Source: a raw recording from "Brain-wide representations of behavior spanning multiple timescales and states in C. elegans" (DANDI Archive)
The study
The authors image calcium in neurons across the head of freely crawling adult C. elegans while measuring locomotion and feeding with a separate camera. They ask how neurons represent behaviour, over which timescales, and how this depends on the animal's state.

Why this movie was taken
It is one of 38 worms, a baseline recording without stimulus; some other animals received a heat pulse. The worm is a young adult of NeuroPAL strain SWF702. Spots are neuronal nuclei, not identified here. Left: GCaMP (brighter when calcium rises) as recorded. Top right: GCaMP centred and rotated to hold the head roughly still. Bottom right: calcium-insensitive red nuclear markers, aligned alike; changes shared by both channels are motion or focus. The clip has 100 volumes, about 0.6 s apart (0 to 59.55 s), taken from about 16 min. Displayed pixels are 0.36 µm. Reversals over 1 s were logged at 0.0-1.2, 15.1-19.8, 37.3-43.9 and 52.3-59.6 s. Each frame is a lightly smoothed maximum projection over depth, so nuclei can overlap; fast movement smears them. Contrast is fixed, bleaching is uncorrected, and the view may be rotated or mirrored.

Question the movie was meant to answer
Does GCaMP brightness change in any head nuclei, beyond changes shared with the red channel, and does any change relate in time to the recorded behaviour?

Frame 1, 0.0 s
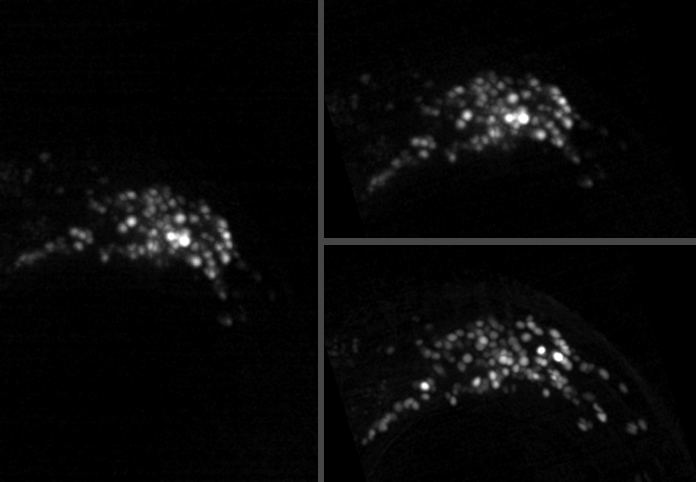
The worm's brain is a set of head ganglia packed around the nerve ring, where sensory neurons, interneurons and head motor neurons form synapses. Most C. elegans neurons signal with graded voltage changes. Depolarisation opens voltage-gated calcium channels, and the calcium reaches the nucleus, where GCaMP reports it with some lag. In other work, command interneurons such as AVA, with partners including AVE, RIM and AIB, rise during reversals, while AVB and RIB are more active during forward crawling. Head motor neurons follow bending and turns. The test here is whether any nuclei change across the logged reversals without a matching change in the red markers.

The worm is now at the end of a logged reversal (until 1.2 s), with its head strongly bent. The single-file nuclei trailing from the dense ganglia are probably the retrovesicular ganglion and ventral cord, which would make this a ventral bend. Two adjacent mid-ganglion nuclei dominate GCaMP but not the red channel, whereas the brightest red nuclei are different cells and the anterior-most nuclei are clear in red yet dim in GCaMP. Calcium therefore probably differs between cells, but unequal reporter expression could produce the same pattern, so a single volume cannot establish activity.

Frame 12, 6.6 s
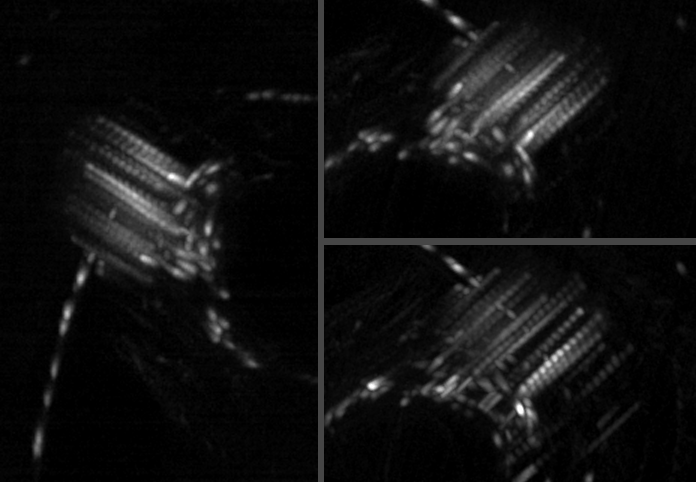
The worm follows its reversal with a deep turn. After 1.2 s the head swings progressively round while staying curled, and by 5.4 s a file of probable ventral-cord nuclei from elsewhere in the body arcs past it, as in an omega-like turn. The cord nuclei nearest the head stay on the inside of the curve, supporting a ventral bend. In other work, SMD and RIV neurons control post-reversal turns (PMC11326294), but none is identifiable here.

Several neurons change as backing gives way to turning. A nucleus posterior to the bright pair is strongest at about 1.2 s and loses about a quarter of its GCaMP by 5.4 s while its red signal holds, so its calcium was probably tied to the reversal. A ventral-edge nucleus just anterior to the pair brightens by about a fifth over 2.4-5.4 s, though crowded red neighbours leave this tentative. A dorsal-edge anterior nucleus is dim through 4.8 s, then nearly doubles by 6.0 s with only a small red change. The pair stays near the display limit, which would hide a modest fall.

At 6.6 s nuclei streak alike in both channels, so rapid head or stage movement makes this volume's calcium unreadable.

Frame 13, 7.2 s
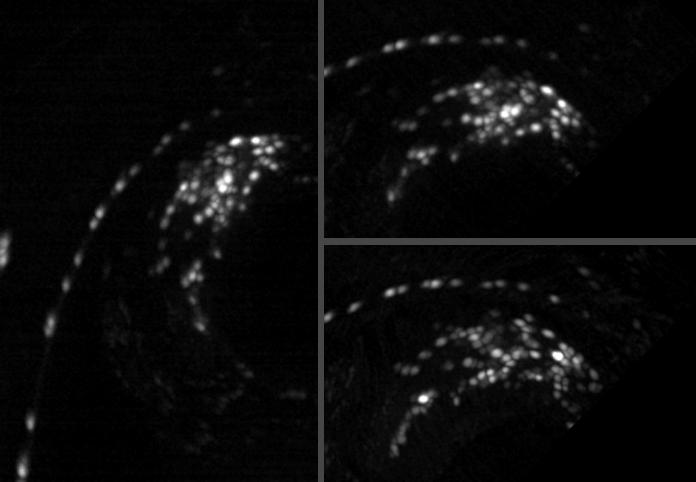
The worm is still in its deep turn, now curled enough that its head lies alongside its own body. The head bends with its probable ventral-cord nuclei on the concave side, while a second cord file arcs past the opposite, dorsal side. A ventral coil would produce this arrangement, because the outer winding's ventral cord faces the back of the enclosed head, so it strengthens the omega-like reading. In other work, sustained ventral muscle contraction, with the dorsal side inhibited, holds such a coil.

Nuclei are sharp again. The mid-ganglion pair remains the brightest in its region, about 6 s after backing ended, so any fall since the reversal is small or hidden near the display limit. The dorsal-edge anterior nucleus now rivals the pair at more than twice its 4.8 s level, while its red counterpart has barely changed. Its neuron has therefore probably gained calcium during the coil, having started to rise before the smeared volume. A second dorsal-edge nucleus further forward also stands out, but bright red neighbours make it harder to read. The nucleus posterior to the pair keeps fading.

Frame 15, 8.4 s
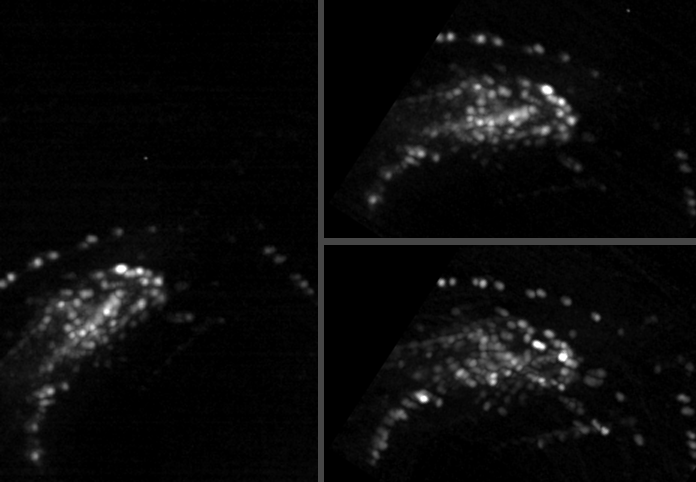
The worm keeps its coil while its body slides past its head. The outer winding's probable ventral-cord nuclei keep their spacing but shift noseward by roughly 20 µm relative to the head ganglia in 1.2 s, in both channels. By 8.4 s more nuclei appear ahead of the nose, probably the same cord continuing around it. Because head and outer winding face the same way in such a coil, this probably reflects forward travel of the body around a lagging head.

The mid-ganglion pair is still brightest in its region at 7.8 s, then becomes part of a streak at 8.4 s. Red nuclei also streak or double, so movement during part of the depth scan explains this better than calcium spreading between cells.

The dorsal-edge anterior nucleus climbs to the display limit by 8.4 s, more than twice its level at the end of the reversal, while its moderate red counterpart is only about a tenth brighter. A calcium rise is therefore more likely than constant high expression. It developed after backing ended, as in a forward-active cell such as RMED (PMC11326294), but the deep ventral bend is an equally possible cause here.

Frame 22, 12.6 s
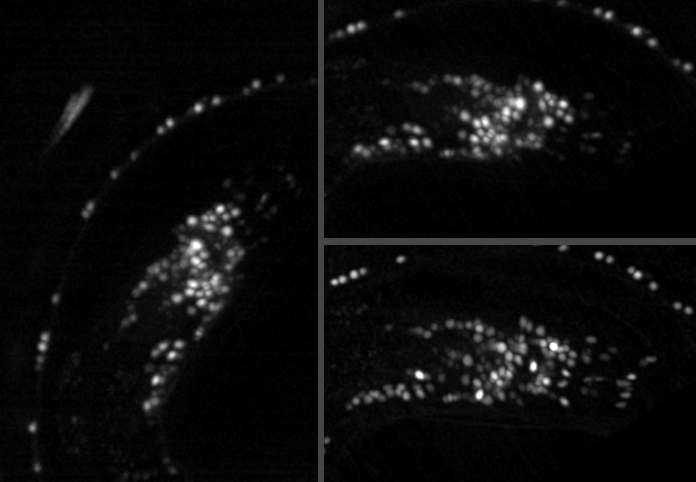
The worm is unwinding its ventral turn. The head and probable retrovesicular nuclei go from sharply curved at 9.0 s to nearly in line by 12.6 s, and the nose nuclei swing from ventral to straight ahead. This probably reflects ventral muscle relaxing as dorsal muscle regains tone. The outer winding keeps moving noseward relative to the head, by roughly another 35 µm over 9.0-12.0 s, partly because the head itself is turning as it opens.

The dorsal-edge anterior nucleus stays at the display limit through 10.8 s, then dims by about 30% by 12.6 s. Its red counterpart dims by about as much over the same volumes, so changing head pose or focus explains most of this fade and a calcium fall is not yet established.

The ventral-edge nucleus stays conspicuous through the unwinding, while the nucleus posterior to the pair has faded to about half its level at the end of the reversal by 9.6-11.4 s. Several ventral-ganglion nuclei look brighter by 12.0-12.6 s, but red nuclei there also brighten. The mid-ganglion pair is bright and somewhat variable 11 s after backing ended, so it did not simply switch off with the reversal.

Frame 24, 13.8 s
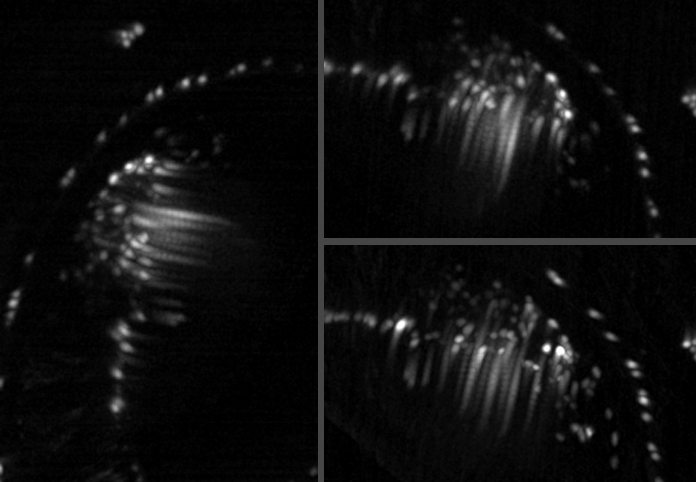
The worm opens its head through straight, with a slight dorsal bend at the neck by 13.2 s, then sweeps it sideways within one volume. Mid-ganglion nuclei smear across the head's axis by up to about 40 µm in both channels, while retrovesicular nuclei smear less, as expected if the head swings about the neck. The whole body shifts too, but the head's sharp nuclei also end much closer to the outer winding, so the swing is probably dorsal, with dorsal muscle contracting as ventral muscle relaxes. The head's apparent curve at 13.8 s mixes depths recorded before and after the swing, so it is not a reliable posture.

At 13.2 s, the last readable volume, the mid-ganglion GCaMP pair is still bright, now before the next logged reversal. The dorsal-edge anterior nucleus stays near its neighbours' level, but its red counterpart is also dimmer than during the coil, so pose still accounts for much of its fade. The ventral-edge nucleus weakens as the ventral bend ends. Calcium changes at 13.8 s cannot be judged.

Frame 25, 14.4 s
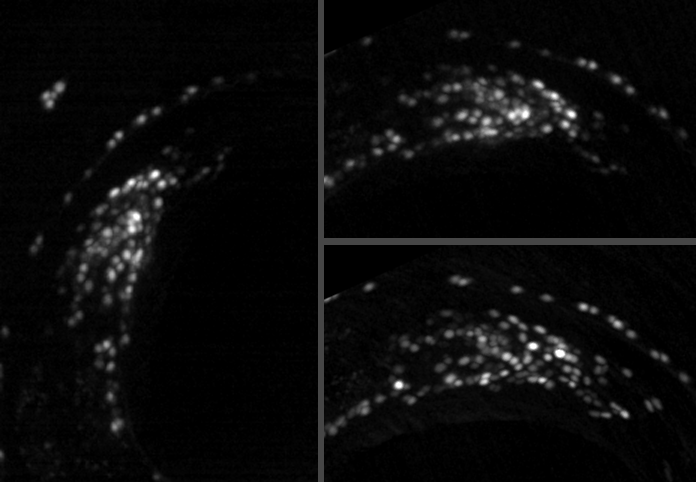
The worm now holds its head in a smooth, shallow ventral curve, nested against its own outer winding, with the retrovesicular and neck nuclei along the concave side. Because the head was nearly straight at 13.2 s and is ventrally curved now, local dorsal contraction is a weaker explanation for the 13.8 s swing than I suggested; the neck or body probably carried the head dorsally.

The outer winding's nuclei keep their spacing but slide about 25 µm tailward past the head, opposite to the earlier noseward travel. The body may already be backing before the reversal logged from 15.1 s, or the head may be pushing forward; stage tracking of the head hides which.

The mid-ganglion pair is sharp and still bright in GCaMP, so it shows no clear pre-reversal change. The dorsal-edge anterior nucleus remains at its neighbours' level despite renewed ventral curvature, but this bend is too shallow to rule out pose as the cause of its earlier fade.

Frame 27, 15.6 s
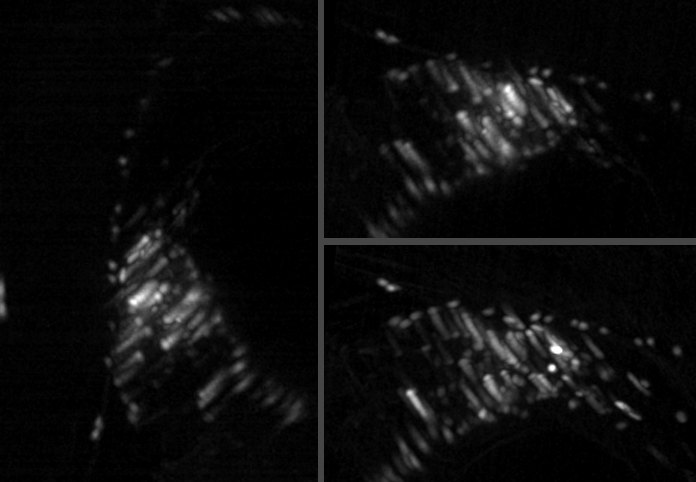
The worm is probably starting the reversal logged from 15.1 s. Its head keeps nearly the same shallow ventral curve at 15.0 s but slips tailward in the camera view, about 18 µm per volume through 15.6 s, while the outer winding slides a further 10-15 µm tailward past it by 15.0 s. That supports backing over the head pushing forward, although stage tracking still hides the true speed. In other work, AVA-type command neurons recruit backward motor neurons at this point; none is identifiable here.

At 15.6 s head and retrovesicular nuclei streak alike, obliquely, in both channels, so the anterior body or stage shifted as a unit, unlike the neck-centred swing at 13.8 s. A few nuclei, including two bright red ones, stay sharp, so the shift spanned only part of the depth scan. The neck looks more sharply bent, but this may be distorted.

The mid-ganglion GCaMP pair is steady at 15.0 s and still prominent, though smeared, at 15.6 s. No reversal-onset calcium change can be judged yet.

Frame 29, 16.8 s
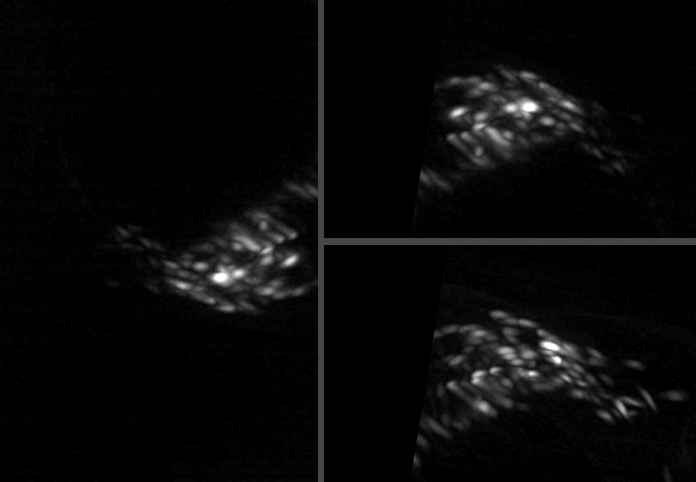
The worm backs by drawing its head around the path its body already follows. The nose turns about 90° between 15.6 and 16.8 s while the ventral side stays concave. The stage can shift the worm but not rotate it, so this turning is real. The ganglia also shift tailward by about 20 µm per volume, and a gap of roughly 30 µm opens to the outer winding by 16.2 s. That winding is out of view by 16.8 s. Together these strengthen the backing reading, with the bend probably kept as the reversal wave passes through the head.

Calcium now changes in opposite directions in different neurons. The mid-ganglion pair rises to the display limit by 16.2-16.8 s, roughly a tenth above its level just before backing, and the limit may hide more. The nucleus posterior to the pair gains about 20-40% over 14.4-15.0 s with no red increase. The dorsal-edge anterior nucleus falls by nearly a third between 14.4 and 16.2 s, and its red counterpart falls much less. In other work AVA-type backward cells and RME-type forward cells show this opposition (PMC13661047), but none is identified here. At 16.8 s smearing and the camera edge limit the reading.

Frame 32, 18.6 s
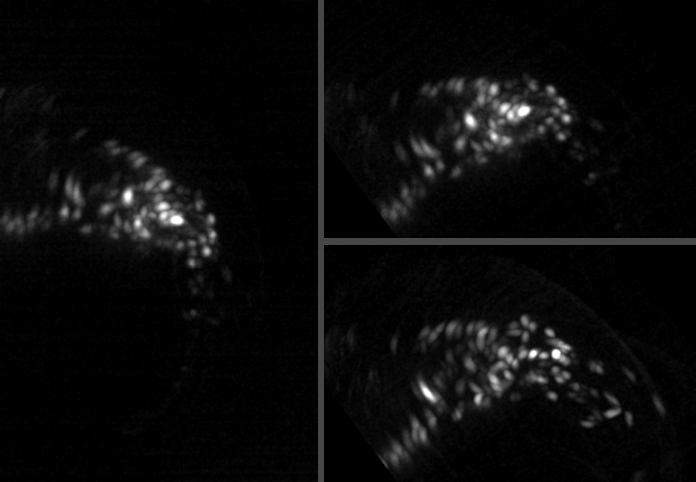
The worm continues backing, and its anterior body keeps turning along a tight arc. The nose-to-neck axis rotates by well over 90° in 1.8 s, the concave side stays ventral, and by 18.6 s the nose is bent sharply relative to the neck. Ventral muscle therefore probably stays contracted through the head and neck. In other work, backward motor neurons (A-type) drive the body wave while head motor neurons set such bends; neither is identifiable here.

The nucleus posterior to the bright pair climbs to the display limit by 18.0-18.6 s, at least half again its 14.4-15.0 s level, while its red counterpart stays steady. A calcium rise with the reversal is therefore likely, and smear or fixed high expression are weaker explanations.

At 18.0 s the pair resolves into at least three nuclei, still at the display limit. The dorsal-edge anterior nucleus is now only slightly brighter than its neighbours, at about half its level before backing, although the head is as ventrally bent as when it was brightest. Ventral bending alone therefore does not explain its activity; backing seems to suppress it. The ventral-edge nucleus is also weak in this ventral bend.

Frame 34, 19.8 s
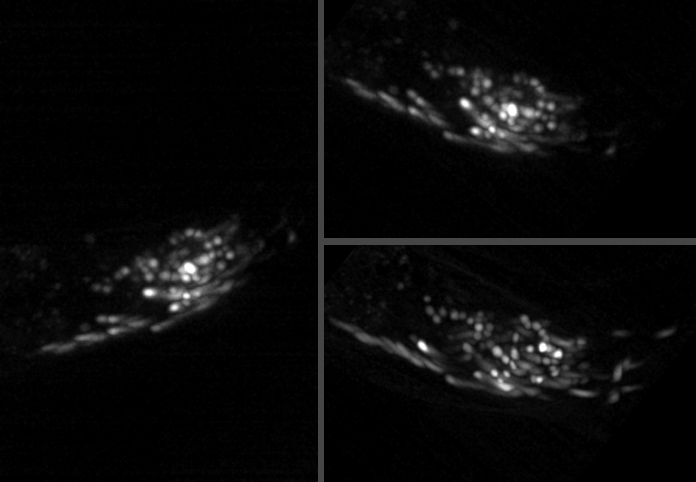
The worm ends its reversal by opening the ventral bend and passing through straight. At 19.2 s the head and retrovesicular nuclei still line a ventrally concave arc, shallower than at 18.6 s; by 19.8 s they form a nearly straight file whose nose end tips dorsally. Ventral muscle probably relaxes as dorsal muscle contracts, perhaps as the backward wave carries the bend out through the nose. The slight dorsal curve is tentative: cord, ventral-ganglion and nose nuclei streak along the body axis in both channels, while central and dorsal nuclei stay sharp, so the worm or stage lurched during part of the depth scan.

The posterior nucleus dips at 19.2 s and is bright again by 19.8 s, and the likely red counterpart dips and recovers with it. Overlap or focus therefore explains the dip, and its calcium probably stays high to the end of backing even as the bend opens. The dorsal-edge anterior nucleus remains low. The mid-ganglion pair stays brightest, at the display limit. Ventral-ganglion nuclei that stand out at 19.8 s have bright red neighbours.

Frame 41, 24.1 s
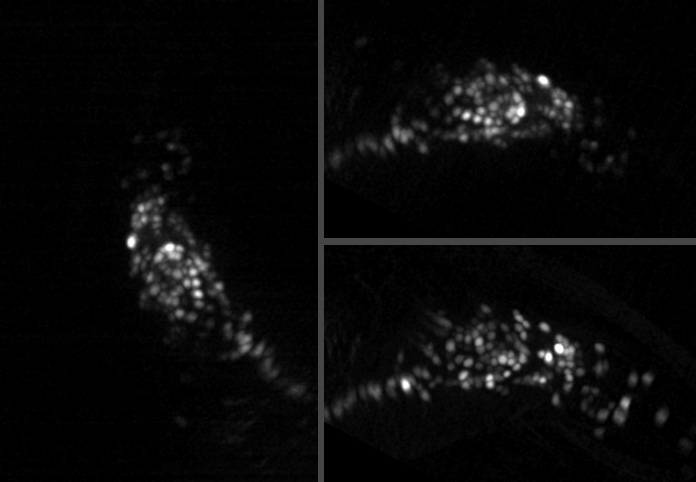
The worm leaves its reversal through a dorsal bend and then sends a ventral bend backward from the nose, as in forward crawling. By 20.5 s the neck's ventral cord nuclei line the convex side, confirming the tentative dorsal curve. The nose tips ventrally by 21.7 s while the neck is nearly straight; by 24.1 s head and neck are both ventrally concave. This nose-first order fits dorsal, then ventral, muscle contraction travelling tailward.

The dorsal-edge anterior nucleus starts to brighten as soon as backing stops. It climbs steadily from about 20 s, doubles by 21.7 s and reaches the display limit by 23.5-24.1 s, while its red counterpart stays moderate. The climb begins while the neck is still dorsally bent, so the change from backing to forward crawling explains it better than ventral bending. In other work RMED, whose cell body is dorsal (PMC4854516), is more active during forward movement (PMC11326294); this nucleus could be such a cell.

The posterior nucleus is still high at 20.5 s in the dorsal bend and declines unevenly from then, as slow nuclear calcium decay would give. The mid-ganglion pair stays near the display limit, showing no clear reversal-end fall.

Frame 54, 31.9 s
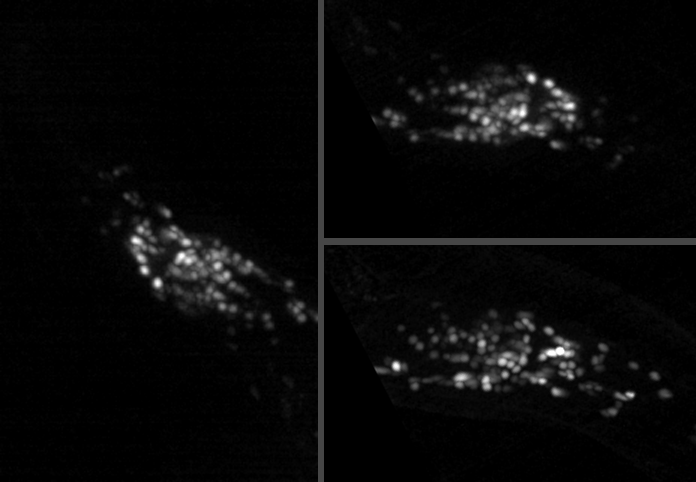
The worm is between logged reversals, and its head and neck bend alternately, as in forward crawling. The ventral bend at 24.1 s gives way to a dorsally concave neck by 25.3 s. The nose tips ventrally again at 27.7 s, head and neck are nearly in line at 29.5 s, and the neck is dorsally concave by 30.7 s. Alternating dorsal and ventral muscle contraction would produce this.

The dorsal-edge anterior nucleus stays near the display limit until about 30 s through both bend directions, then eases by about a fifth by 31.9 s. Its activity therefore follows forward crawling rather than either bend. Its posterior neighbour is dim at 26.5 s, rises roughly threefold by 28.9 s and is the brightest at the dorsal edge now. Likely red counterparts stay moderate, so a second neuron probably gains calcium several seconds into the forward run while the first stays active.

The mid-ganglion pair declines slowly, by about 15% from its 22-26 s level, while red in the same region does not. Its calcium probably falls during forward crawling, as expected of a cell more active in backing, although overlap could contribute.

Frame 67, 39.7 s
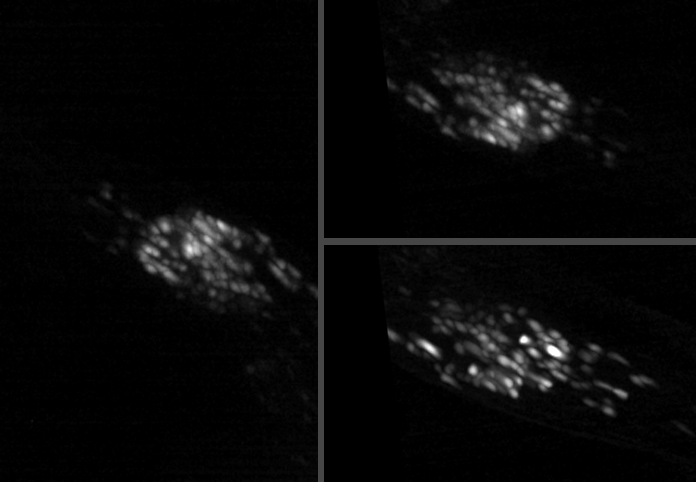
The worm keeps bending its head through forward crawling, then enters the reversal logged from 37.3 s. Neck and nose are ventrally concave at 33.1 s, straighter at 34.3 s, oppositely curved at the neck by 36.1 s and mildly ventrally concave again at 37.3 s, so dorsal and ventral muscle probably keep alternating. By 39.7 s the head has turned toward the line its neck held at 37.3 s, as expected if backing draws it along the body's path.

Both dorsal-edge neurons lose calcium progressively. The anterior one drops by about a quarter between 33.7 and 37.3 s, before backing, and by another third by 39.7 s; its posterior neighbour falls similarly. Likely red counterparts change far less, and no step follows the individual bends. Forward activity was therefore already waning before the reversal deepened the fall.

The mid-ganglion pair also falls, to about a quarter below its level in the 16-24 s period, then recovers by roughly a tenth early in backing. This fits a reversal-linked rise but is small. The posterior nucleus is at its dimmest so far, so it has not joined this reversal. At 39.7 s nuclei streak along the body axis in both channels, so smaller calcium changes cannot be judged.

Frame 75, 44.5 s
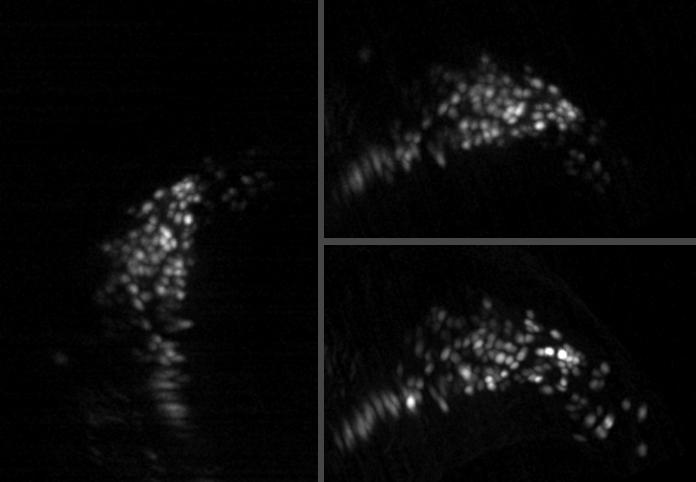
The worm finishes backing and goes into a ventral turn. At 42.1-42.7 s the probable ventral-cord nuclei still curve along the convex side, so the neck is dorsally bent. By 43.9 s, the logged end of the reversal, the neck is nearly straight and the nose tips ventrally. At 44.5 s nose, head and neck form one ventrally concave arc, so ventral muscle is probably contracting as dorsal muscle relaxes. Cord nuclei streak across the body axis in both channels while head nuclei stay sharp: the neck swung as the bend deepened. This resembles the exit from the first reversal, whereas the second ended in a dorsal bend.

The ventral-edge anterior nucleus brightens from about 40 s, before the bend turns ventral, and is strongest at 43.9-44.5 s. Its neuron probably gains calcium ahead of the turn. In other work RIV starts rising at the very end of reversals and peaks in ventral turns (PMC11326294), which this resembles, though the cell is unidentified.

The mid-ganglion pair peaks at 42.1-43.3 s and drops by about 15% at 43.9 s, just as backing ends, supporting a reversal link. The dorsal-edge nucleus stays low throughout backing. The posterior nucleus rises only slightly.

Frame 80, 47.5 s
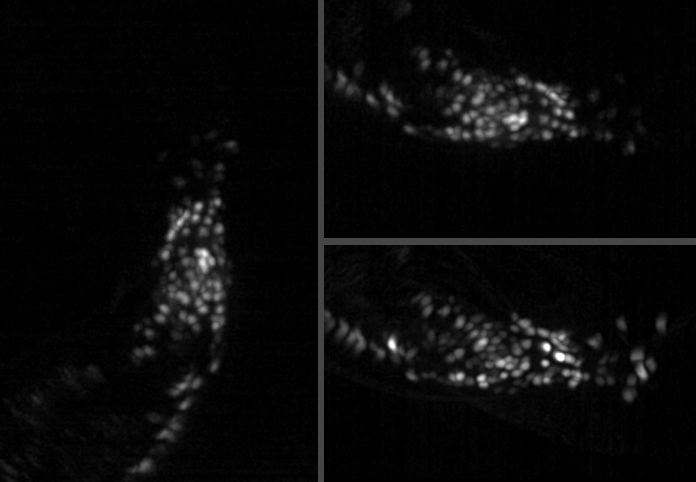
The worm converts its post-reversal ventral bend into a dorsal one. The neck is still deeply ventrally concave at 45.1 s and shallower at 45.7 s. By 46.9 s the probable cord nuclei line the convex side, and the dorsal bend deepens by 47.5 s while the head axis swings dorsally by about 50°. Dorsal muscle probably contracts as ventral muscle relaxes. What I called a ventral turn was therefore a brief bend, unlike the sustained coil after the first reversal.

The ventral-edge anterior nucleus stays conspicuous in GCaMP through 46.3 s, then loses more than half its brightness by 47.5 s. Crowded bright nuclei make its red counterpart uncertain, but its earlier persistence through the coil and its fall here both follow the ventral bend. A turn-related head motor neuron would behave this way.

The mid-ganglion pair fluctuates at roughly a fifth below its level in the first 25 s. A small rise at 46-47 s, without backing, shows that it is not controlled by reversals alone. The dorsal-edge anterior nucleus begins to recover, gaining about a quarter since the reversal ended, much more slowly than after the previous reversal.

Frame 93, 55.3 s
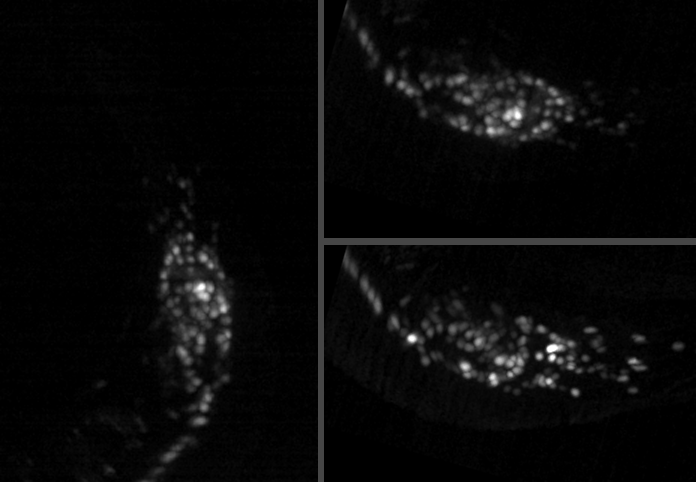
The worm carries its bends forward, then begins the reversal logged from 52.3 s. The neck's dorsal bend straightens and the nose tips ventrally by 48.7 s; by 51.7 s the head is ventrally concave. Early in backing the head nearly straightens (54.1 s), then by 55.3 s the neck swings into a clear dorsal bend, with cord nuclei on the convex side. Dorsal muscle there probably contracts as ventral muscle relaxes.

The dorsal-edge anterior nucleus climbs through the forward run, peaks at 50.5-51.7 s and loses about half its GCaMP by 55.3 s, with a smaller red dip. This is the third onset of backing at which it falls or keeps falling, and it stayed active through dorsal bends during forward crawling, so backing is a better explanation than the dorsal bend. The ventral-edge nucleus does not recur with the 51.7 s ventral bend.

The mid-ganglion pair is at a low level at 51.7-52.9 s, then rises about 30% by 55.3 s while red in the same region does not increase. This is its clearest reversal-linked rise, because here it starts well below the display limit, and it agrees with the smaller rises at the two earlier onsets.

